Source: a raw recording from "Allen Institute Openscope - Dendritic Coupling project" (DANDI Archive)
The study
Awake, head-fixed mice, free to run on a wheel, watch a screen while a two-photon mesoscope records two depths of a visual cortical area at once. The project asks whether coupling between apical dendrites and cell bodies depends on how well visual input matches predictions. Mice were habituated to Gabor-patch sequences and natural movies, whose patterns were violated in later sessions.

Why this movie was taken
It is one of many recordings, here with natural movies in their habitual forward direction; not chosen for its content. Female mouse 621602 (Rbp4-Cre;Camk2a-tTA;Ai93, 164 days), primary visual cortex; GCaMP6f in layer 5 pyramidal neurons brightens as calcium rises with activity. Left: nominal depth 18 µm, aimed at apical dendrites. Right: 349 µm, aimed at cell bodies. Bright cells may ghost at the same spot in the other panel. Clip 0–42.55 s, 160 frames, each averaging 3 raw frames (11.2 Hz; about 0.27 s per frame), motion-corrected and denoised; contrast fixed separately per panel; scale not recorded. Movies: 'worms' 0.8–9.8 s, 'Touch of Evil' 10.8–19.8 and 20.8–29.8 s, 'worms' 30.8–39.8 s, 'Touch of Evil' from 40.8 s; 1 s blanks between. Recorded running speed 0 cm/s throughout.

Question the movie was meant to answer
Does activity change in either plane during the movies and blanks, and if so, where, when, and how are the two planes related?

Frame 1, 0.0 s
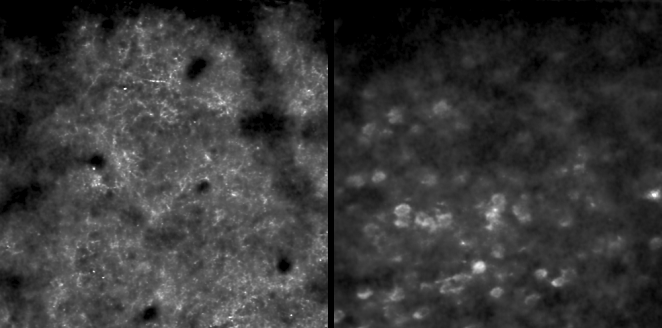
Layer 5 pyramidal neurons, major output cells of visual cortex, span the two planes: their cell bodies lie deep, and each sends an apical dendrite up to branch as a tuft near the brain surface. In other work, basal dendrites collect much of the local and feedforward input, while tufts receive more long-range feedback; spikes can also travel back up the trunk, and tuft calcium spikes can promote somatic bursts. Familiar movies in their usual order will probe how these compartments respond to largely predictable input.

Just before the first movie, the superficial plane is a dense mesh of fine GCaMP6f-filled processes with bright points and short segments, consistent with interwoven tufts from many neurons. Unlabelled blood vessels leave round and branching gaps. In the deep plane, scattered somata appear mostly as rings because the indicator stays largely out of the nucleus. A few are brighter, including one filled-looking cell, which could be active, rich in indicator or unhealthy with nuclear filling; one frame cannot tell.

The mouse is still, and there is no sign of a population-wide burst, though this frame sets only a baseline. No dendrite can be traced to its soma, and coincident bright spots may be ghosts between planes.

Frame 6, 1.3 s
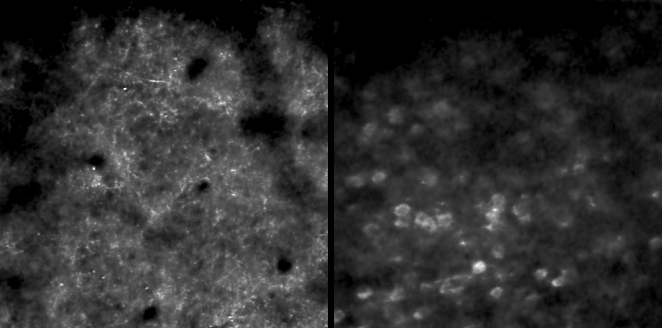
One deep layer 5 structure, probably a cell body at the lateral edge of the field, is recovering from activity that began before the clip. Its GCaMP6f signal is brightest at 0.0 s, falls sharply by 0.3–0.5 s and is faint by 1.3 s. That course fits calcium being cleared and GCaMP6f losing its bound calcium after a brief burst of spikes. Because the fall precedes movie onset at 0.8 s, the burst was not a response to "worms". The filled-looking soma stays bright, which favours high indicator level or nuclear filling over a passing transient.

In the first half second of the movie, neither the tufts nor the somata show a clear shared response. The haze drops in both planes around onset, even over vessels and dark margins, so it is probably less monitor light leaking in, not neurons falling silent. The superficial mesh keeps its pattern, and no tuft change visibly matches the fading deep signal.

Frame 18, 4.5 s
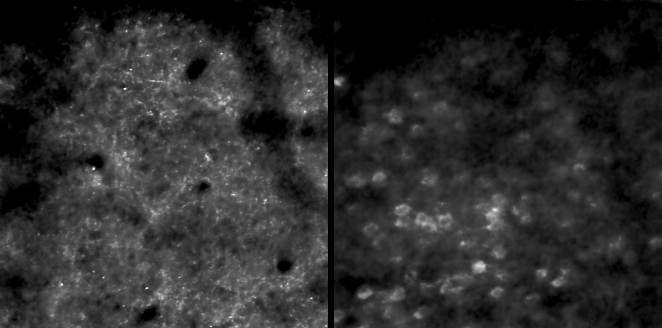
Individual layer 5 neurons now fire at different moments during "worms", a sparse, staggered pattern rather than a shared response. One deep soma brightens by 2.4 s, peaks at 2.7 s and is largely recovered by 3.5 s, as expected of a brief spike burst followed by calcium clearance. A second, at the field's edge, creeps up from around 2.4 s, jumps by 3.7 s and is still bright at 4.5 s, suggesting longer or repeated firing. A third flares more modestly, peaks at 4.3 s and is fading by 4.5 s.

In the tuft plane, a beaded line of GCaMP6f signal brightens by 2.4 s, stands out at 2.9 s and fades by 3.5 s, probably one dendritic branch. A nearby cluster of tuft processes is brightest at 2.9–3.5 s. These could reflect back-propagating spikes or local dendritic spikes. The branch overlaps the first soma in time, but no visible trunk links them. Neither has a matching flash at the same spot in the other plane, so ghosting is unlikely. One presentation cannot show that the movie drove any of this.

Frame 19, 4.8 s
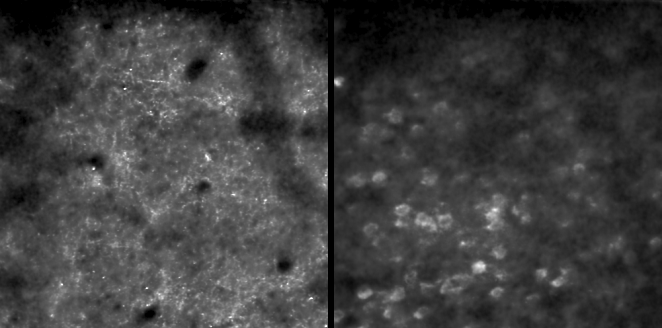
The layer 5 neurons show little new activity over this quarter second. The background lifts in both planes at once, and it does so even inside blood vessels and along the dark margins, where there are few or no labelled processes. The lift adds about the same amount over dim and bright tissue and in both planes, whereas a population burst should brighten the GCaMP6f-filled cells and dendrites most. The likeliest cause is extra light reaching the detectors. The monitor is a plausible source, but nothing recorded here identifies it.

The deep soma at the field's edge had been fading and now brightens again, so it has probably resumed firing and is not just slow to clear calcium. In the tuft plane, a straight branch stays visible in both frames without a new flash. Only one small point low in the tuft field brightens, in a place with no active soma below, so it may be a local dendritic or axonal event.

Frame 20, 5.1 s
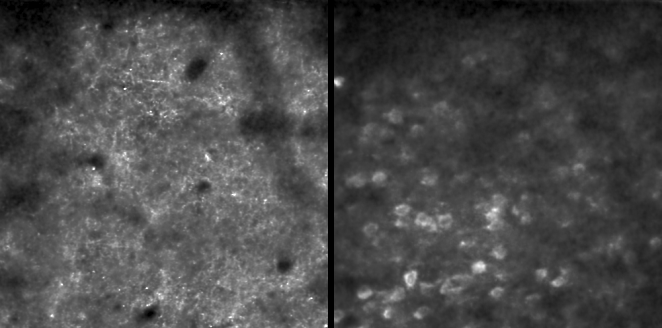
One layer 5 neuron has just fired, probably a short burst of spikes. Its cell body, a dim ring at 4.8 s, is among the brightest in the deep plane a single frame later. Such a steep rise fits calcium entering through voltage-gated channels during spiking and binding GCaMP6f within a fraction of a second. The nucleus stays darker than the surrounding cytoplasm, so this looks like a healthy cell responding, unlike the steadily filled-looking soma nearby. Adjacent somata hardly change, which extends the sparse, staggered firing and rules out background light as the cause. The edge soma is still bright.

The tuft plane shows no clear matching flash, either at the same spot, which argues against ghosting, or along a branch. Back-propagating spikes would reach the tuft within milliseconds, so they may have weakened on the way, or this cell's tuft may be too dim to resolve or outside the imaged plane. Whether the "worms" scene triggered the burst needs the repeat.

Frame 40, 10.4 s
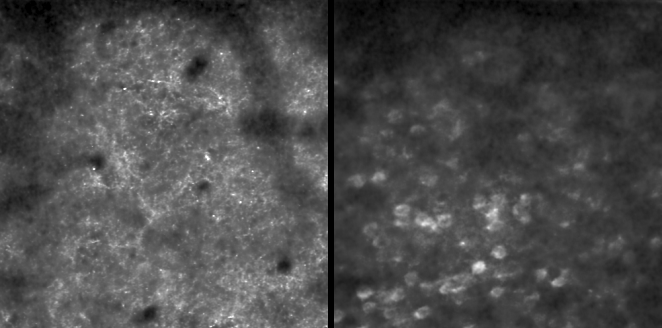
The layer 5 neurons keep firing in turn through the second half of "worms", then quieten before it ends. The soma that fired at 5.1 s peaks at 5.4 s, has lost about half its signal by 6.2 s and most by 7.0 s, a single burst clearing, though a few later spikes could have slowed the decay. It fires again at 8.6 s. Its neighbour flashes at 7.0 s, two lower somata around 7.5–8.3 s, and the ring-shaped cell beside the filled-looking one at 8.6 s, in the same frame as the first soma's second burst. The edge soma's calcium has largely cleared by about 7–8 s.

Small tuft segments brighten at 5.4–5.9 s, a few branches at 7.0 s and several widely spaced segments at 7.5–7.8 s, fading by 8.6 s. They overlap the somatic flashes in time but mostly not in position, so could be back-propagating spikes or dendritic spikes, in one tuft or several. The first soma's second flash has no clear tuft partner.

By 9.6 s firing has largely died away, and the blank at 10.4 s brings no new flash, so the lull is not a visible offset response.

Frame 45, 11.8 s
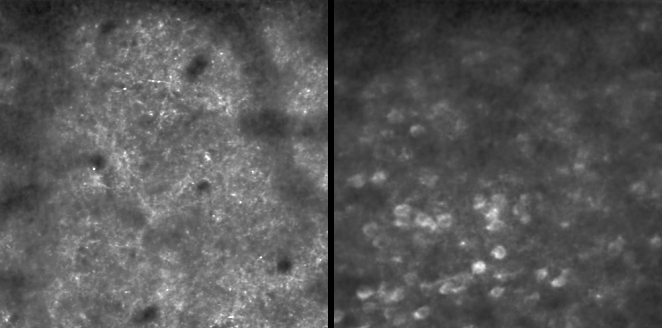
A few layer 5 neurons fire one after another as "Touch of Evil" begins at 10.8 s. One soma in the central cluster, dim at 10.7 s, flares at 11.0 s, is brightest at 11.2 s and has lost more than half its signal by 11.8 s, as expected of a short spike burst followed by calcium clearance. The soma beside the filled-looking cell peaks later, at 11.5 s, and an isolated soma nearer the sparse side of the field brightens modestly from 11.2 s, peaks at 11.5 s and is fading at 11.8 s. Most neighbours barely change. The timing would allow a response to movie onset or its opening scenes, but the cell beside the filled-looking one also fired during "worms"; the repeat at 20.8 s will test this.

The tuft mesh shows no comparable flash, only a short segment near a vessel and a compact point brightening modestly around 11.2 s, with no traceable link to these somata. The later background lift spans both planes and vessels equally, so it is stray light and not population activity.

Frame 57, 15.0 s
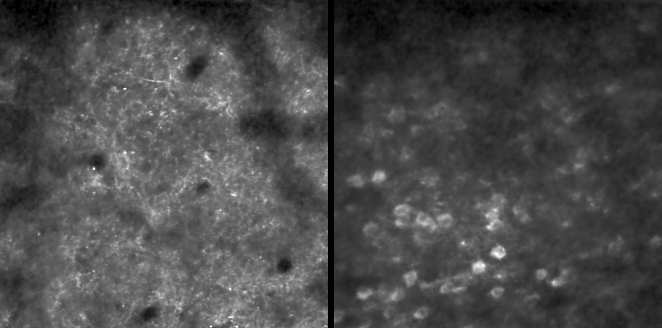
Layer 5 neurons continue to fire sparsely and at different times through "Touch of Evil". The isolated soma active at 11.8 s fades over the next second as its calcium clears. At 12.8 s a soma just below the central row flares, dims by 13.4 s and brightens again at 13.9 s, suggesting two short bursts. A compact spot near the filled-looking cell also flashes at 12.8 s; being much smaller than a soma, it may be a dendrite crossing the plane, perhaps the apical trunk of a deeper neuron.

By 15.0 s the ring-shaped cell beside the filled-looking one brightens strongly, and a lower soma emerges at the same time. That lower soma is the one that fired at 5.1 s, and both times it rose about 4.2 s after a film began. Two different films are recorded there, so this is either coincidence or a response to something they share at that moment.

The somatic events have no position-matched tuft flash, but two small tuft segments brighten at 13.4–13.9 s, near the second of the two bursts. No process links them to that soma. Both backgrounds darken at 15.0 s, even at the margins, a loss of stray light, so the two somata brighten against that trend.

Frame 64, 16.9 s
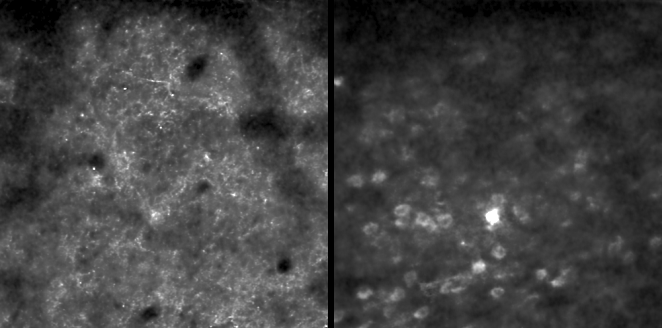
One layer 5 neuron in the right-hand cluster has just fired strongly, probably a high-frequency burst. Its cell body is unremarkable at 16.3 s, then outshines every other soma at 16.6 s and stays there at 16.9 s. The display is clipped, so neither its peak nor its nucleus can be judged. Close neighbours barely change, so this is not a shared cluster response.

Earlier bursts are ending: the lower soma fades by 15.5 s, while the ring-shaped cell peaks around 15.3 s and is mostly recovered by 16.1 s as calcium clears. A structure at the field's edge flares at 15.3 s and declines more slowly, suggesting prolonged firing.

A tuft-plane patch brightens by 16.9 s, but at nearly the same spot as the clipped soma, so it may be a ghost and cannot count as dendritic coupling. A compact point at the end of the straight tuft branch appears from 15.5–16.1 s, before this burst and without a matching deep position, so it is a better candidate for local dendritic or axonal calcium.

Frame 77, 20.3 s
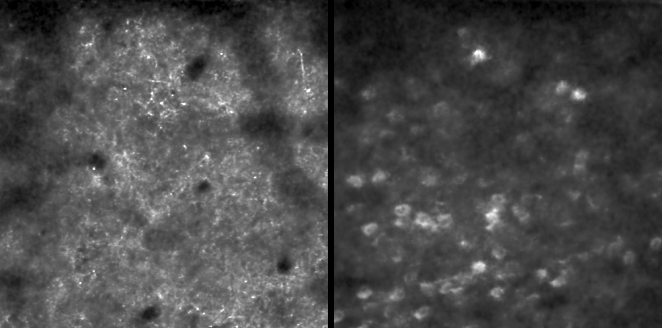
Layer 5 neurons keep firing in turn, and both compartments become active together around 18.2 s. The clipped soma has largely cleared its calcium by 17.4 s. One in the lower row flares at 17.4–17.9 s and is dim by 18.7 s, as expected of a brief burst, while others peak at 18.2, 18.5, 18.7 and 19.8 s. At 18.2–18.5 s at least three short tuft segments, strung across the lower half of the tuft field, light up together from near baseline and are gone by 19.0 s. No active soma lies at their positions, so this is dendritic calcium in one or several tufts, overlapping the somatic bursts in time.

At 20.3 s, about half a second after the movie ends, three somata in the sparse region are bright. One had flashed around 18.7 s; one of the adjacent pair had also risen then, and the other had been climbing slowly since about 18 s. Their strongest firing falls in the blank, but activity that began during the film weakens an offset-response reading, and the first blank showed none.

A thin tuft branch also stands out at 20.3 s, away from these somata's positions, so it is probably dendritic calcium. In contrast, a tuft-plane patch at 17.9 s lies where the lower-row soma flares and may be its ghost.

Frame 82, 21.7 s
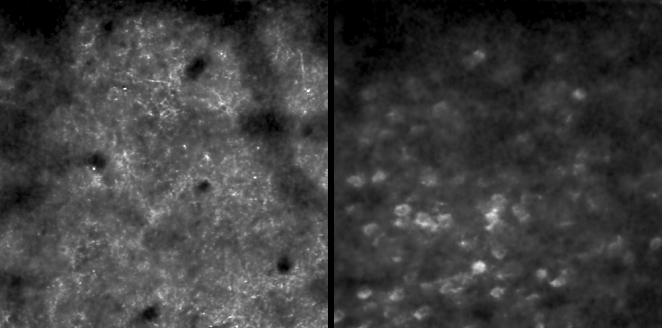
A set of tuft branches becomes strongly active around the end of the blank, while the deep somata active after the previous film recover. The thin branch already visible at 20.3 s brightens further by 20.6 s, and a distant hooked branch joins it by 20.6–20.9 s. Fine processes in the upper mesh and shorter segments near the lower edge rise and fall over the same half second. The two main branches fade at 21.1 s and are near baseline by 21.4 s. This graded rise and fall, in selected branches of an otherwise stable mesh, makes calcium entry more likely than focal shift. Neither main branch has a matching deep flash, so ghosting is unlikely. Because the event began before the 20.8 s onset, the repeat did not trigger it.

In the deep plane, one of the adjacent pair peaks near 20.6 s while the other two somata decline, overlapping the tuft events in time. Shared back-propagating spikes are possible, but no trunk links them, and local dendritic spikes fit equally well. A small soma nearby flashes weakly at 20.9 s. Neither the central-cluster flare of 11.0 s nor the ring-shaped cell's rise after it recurs at 21.1–21.4 s, so these were not reliable responses to the opening of the film as recorded.

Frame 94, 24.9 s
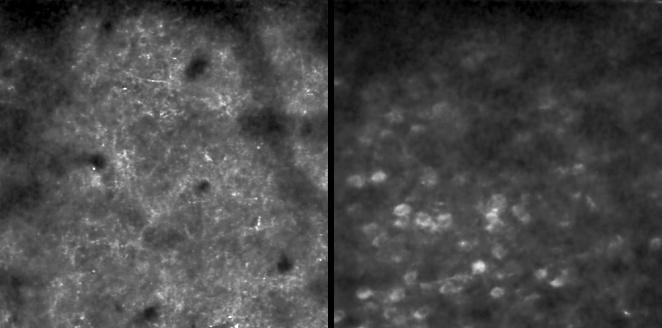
Small segments of the tuft plane become active one after another in the fourth second of the "Touch of Evil" repeat, while most layer 5 somata stay quiet. A segment in the lower tuft field and a spot beside a vessel appear by 23.8 s, peak at 24.1 and 24.4 s and fade by 24.6–24.9 s. A beaded branch nearby, barely visible at 24.4 s, is bright at 24.6–24.9 s. The mesh around them hardly changes and no matching deep flash appears, so local dendritic spikes or back-propagating spikes in a few tufts are more likely than a field-wide signal or ghosting.

In the deep plane, the two somata still bright in the sparse region finish clearing calcium by about 23 s. A compact structure near the lower lateral edge flashes at 24.4 s and is already fading at 24.9 s; it is small enough to be a dendrite rather than a soma. A ring-shaped soma at the top of the central row flashes briefly at 24.6 s, and one of a pair of somata brightens modestly at 24.9 s. That cell also rose modestly about this far into the first showing, at 14.2–15.3 s. The double flare of 12.8 and 13.9 s, however, does not recur at 22.7 or 23.8 s, so any locking to the film as recorded is weak.

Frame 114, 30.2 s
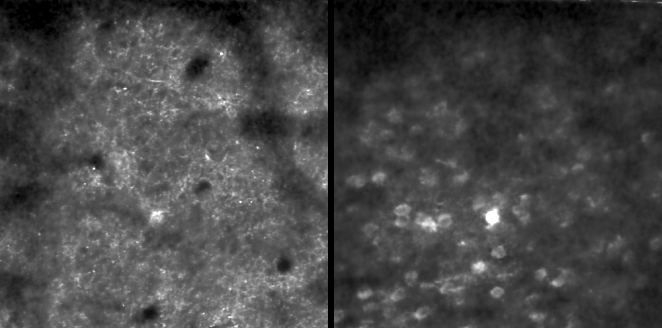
The layer 5 population leaves a quiet stretch for a cluster of strong bursts as "Touch of Evil" ends. Little fires from 25.7 to 27.6 s beyond one brief deep flash. The ring-shaped cell and the lower soma then burst together, peaking at 28.6 s; the ring-shaped cell is back near baseline by 29.7 s. Both cells also peaked together at 8.6 s, likewise 7.8 s after a film began, although that film is recorded as "worms". In the first recorded "Touch of Evil" showing neither fired at this point, so the latency repeats but not with the film as recorded.

Several somata flare between 28.9 and 29.4 s. One central soma is back near baseline by 30.2 s, while another still holds over half its signal. A thin process beside the first was already brightening at 27.8 s, so it does not simply follow that soma. Scattered tuft segments light up at 28.9–29.2 s, away from these somata, so they are real dendritic calcium sharing the cluster's timing but untraceable to a cell.

A right-cluster soma, probably the one that burst at 16.6 s, saturates by 29.7 s and stays so into the blank at 30.2 s, so its burst began before the film ended and is not an offset response. The rounded tuft-plane patch at its position is again likely a ghost.

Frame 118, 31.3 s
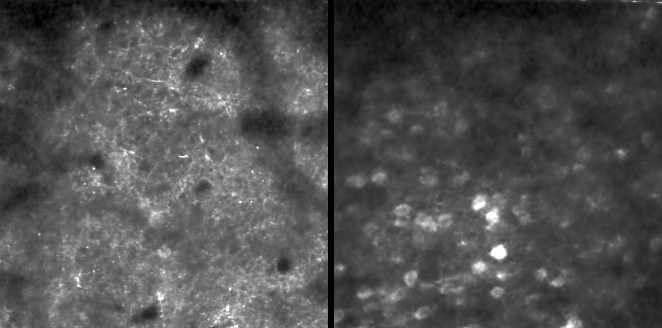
Both compartments of the layer 5 network become active in a cluster just after "worms" restarts at 30.8 s, the broadest near-coincidence so far. As the saturated right-cluster soma clears calcium, its upper neighbour flares at 31.0 s; this is the same cell that fired at 11.0 s. The ring-shaped cell beside the filled-looking one starts rising by 31.0 s and saturates at 31.3 s, probably through repeated spikes. A lower soma and a structure at the lower edge also brighten by 31.3 s, while most other somata barely change.

In the tuft plane, a short curved segment emerges at 31.0 s, and by 31.3 s several scattered branches join it, consistent with back-propagating or dendritic spikes in several tufts. The faint patch at the ring-shaped cell's position is probably a ghost, as is the fading patch at the right-cluster soma's.

The central-cluster cell and then the ring-shaped cell also fired in this order at 11.0 and 11.5 s, just after an earlier onset, which suits a visual onset response. Yet no such pair appeared after the onsets at 0.8 and 20.8 s, and the onset it matches is recorded as the other film. A shift in arousal or shared network input could equally contribute.

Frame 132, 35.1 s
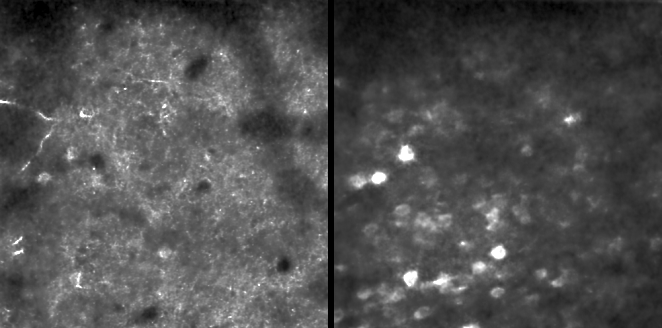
Layer 5 activity subsides after the "worms" onset and then surges in both compartments. More tuft segments join at 31.6–31.8 s, as the ring-shaped cell stays saturated, then both fade, the cell showing a dark-nucleus ring by 32.6 s. Somata flash one by one from 32.6 to 34.0 s. The ring-shaped cell rises steadily from 33.7 s, before the wider event.

By 35.1 s at least four other somata have jumped from dim to saturated or nearly so within two frames, while most neighbours stay unchanged, suggesting strong bursts in a subset of cells. A long forked tuft dendrite, barely visible from 33.2 to 34.5 s, lights up from 34.8 s on both sides of its branch point. That extent favours a tuft calcium spike or a back-propagating burst over a local spot, but no trunk links it to a soma. Rounded tuft-plane patches over several flaring somata are probably ghosts. An elongated tuft segment above the lower soma is different: it is already bright at 34.5 s, before that soma peaks, so it is dendritic.

The lower soma also fired about 4.2 s into the three earlier films, weakly in the third, so its timing repeats even though the size of this surge does not. Something shared by these moments may drive that cell, with network input or arousal enlarging the response.

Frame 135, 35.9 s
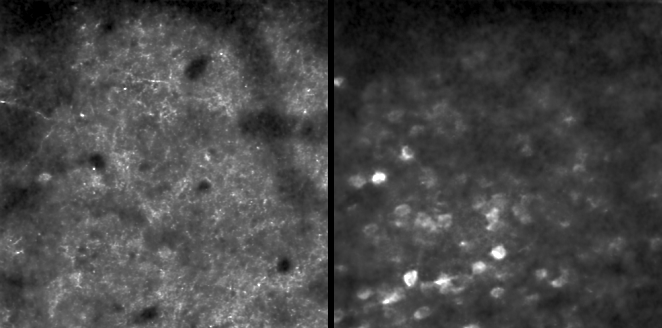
The wide surge is ending in the tuft, while several layer 5 somata are still loaded with calcium. Both sides of the forked tuft dendrite still glow at 35.3 s, drop sharply by 35.6 s and are faint threads by 35.9 s. This shared decay fits one event spanning the branch point, either a dendritic spike or a back-propagating burst. The other bright tuft segments fade too.

One sparse-region soma, bright at 35.1 s, has nearly recovered by 35.9 s. The ring-shaped cell dims only slightly, and the lower soma, a process-like cell beside it and one of the paired somata remain bright, while the right cluster itself stays quiet. Thin dendrites clear calcium quickly because of their high surface-to-volume ratio, though continued somatic firing or display clipping could also explain the lag. Meanwhile a lower-row soma jumps at 35.3 s and peaks at 35.6 s, and a structure at the lateral edge rises, so staggered firing continues without a visible new tuft event.

The tuft-plane patch matching the steadily bright filled-looking soma persists, while patches matching fading somata weaken, which supports ghosting.

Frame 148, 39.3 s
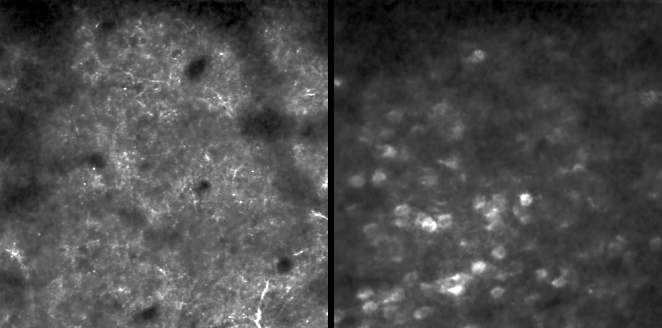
The layer 5 network settles after the surge, then becomes active again near the end of "worms", most abruptly in the tuft. The loaded somata, including the ring-shaped cell, dim steadily through 36.4 and 36.9 s and are mostly recovered by 37.5 s, as expected of calcium clearance with little further firing. Firing then resumes in turn: one central-row soma flares at 38.3 s and dims by 38.8 s, its neighbour peaks at 39.3 s, and lower-row somata jump only in that last half second.

At 39.3 s a thick, forked tuft dendrite lights up with several distant branches, all unremarkable at 38.8 s. None has a deep match, so ghosting is unlikely; dendritic spikes or back-propagating bursts in several tufts fit, but no trunk identifies the parent cells.

Fainter processes that appear from about 36.9 s and persist in both planes may reflect a small focal shift. The first "worms" showing was quietening at this point, so strict scene-locking looks unlikely; shared input or arousal could contribute.

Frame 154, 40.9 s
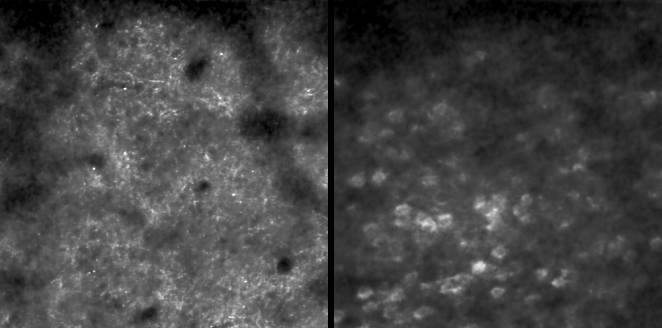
The tuft event spreads to further layer 5 dendrites before both compartments fall quiet in the blank. At 39.6 s the thick forked dendrite is still bright, and new segments light up beside the central vessel and in the upper field; one upper segment is strongest at 39.9 s. These staggered onsets suggest several dendritic or back-propagating events, perhaps under shared input. Starting before "worms" ended at 39.8 s, they are not an offset response. The forked dendrite dims through 40.1 s, and it and most other branches are near baseline by 40.4 s.

Deep somata that burst at 39.3 s, including the lower-row cells and one beside the right cluster, are already dimming and largely clear their calcium by 40.4 s. At the lateral edge a rounded soma jumps at 39.6 s and peaks at 39.9 s, directly beneath a tuft dendrite that lights up with it. The dendrite is thin and forked where the soma is round and broad, so ghosting is unlikely to explain the pair. This is the clip's best candidate for one cell active at both ends, though tufts spread widely and no trunk is seen.

The blank brings no new somatic burst, and at 40.9 s, just after "Touch of Evil" begins, no clear onset response has appeared yet.

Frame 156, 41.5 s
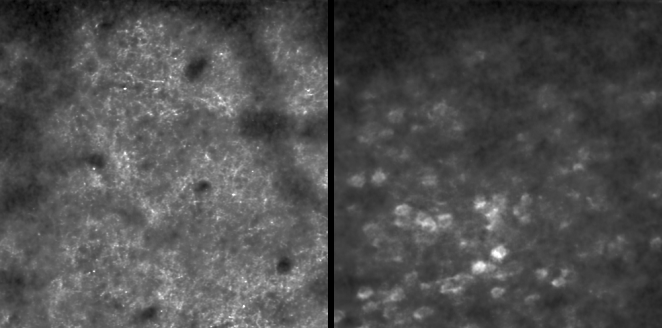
Two layer 5 neurons fire in succession as "Touch of Evil" restarts at 40.8 s, while the rest of the deep population stays quiet. One soma in the central cluster flares at 41.2 s and has lost about half its rise by 41.5 s, so this was probably a short burst. The ring-shaped cell beside the filled-looking one barely changes at 41.2 s, then jumps by 41.5 s.

The same two cells fired in the same order at 11.0 and 11.5 s, and again at 31.0 and 31.3 s, but neither fired after the onsets at 0.8 or 20.8 s. As recorded, the matching onsets belong to both films and one "Touch of Evil" onset does not match. Stray background light shows the same division: it rises after these three onsets and falls after the other two. The cells may therefore follow a feature such as brightness at onset, or what was shown may not follow the recorded film names. The ring-shaped cell's frequent firing at other times still allows coincidence.

The tuft branches show no matching flash or ghost; only a compact point low in the field brightens slightly around 41.7 s, perhaps a small dendritic or axonal site. These somatic events again lack a resolvable tuft partner.

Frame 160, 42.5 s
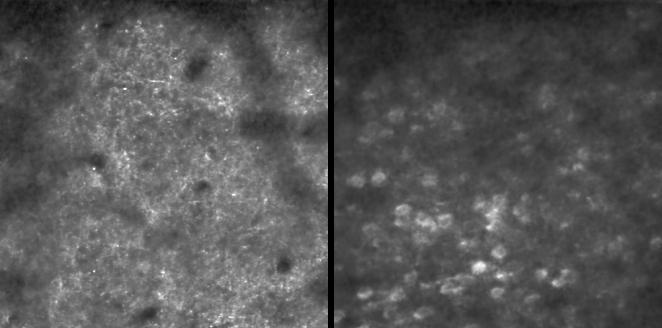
The ring-shaped layer 5 cell finishes a brief burst and clears its calcium, with no sign of sustained firing. It is still bright at 41.7 s, drops sharply by 42.0 s and shows a dark-nucleus ring again by 42.5 s, while the filled-looking neighbour stays bright. The central-cluster soma settles by 42.0 s.

A compact structure beside the filled-looking soma emerges at 42.3 s and brightens by 42.5 s; it is the same spot, perhaps a dendrite crossing the plane, that flashed at 12.8 s. The soma below the central row that flared at 12.8 s also lifts slightly, too weakly to call a burst. So the order seen after the 10.8 s onset, central-cluster soma, ring-shaped cell, compact spot, has played again within two seconds of this one, which makes chance a poorer explanation than for any single flash.

The tuft mesh stays quiet and its low compact point fades, so this onset shows somatic activity without a resolvable tuft partner. Across the clip, firing was mostly sparse, with several clusters involving both planes. Some cells repeated their latency after film onset, though not in step with the recorded film names, and no consistent blank response was evident.

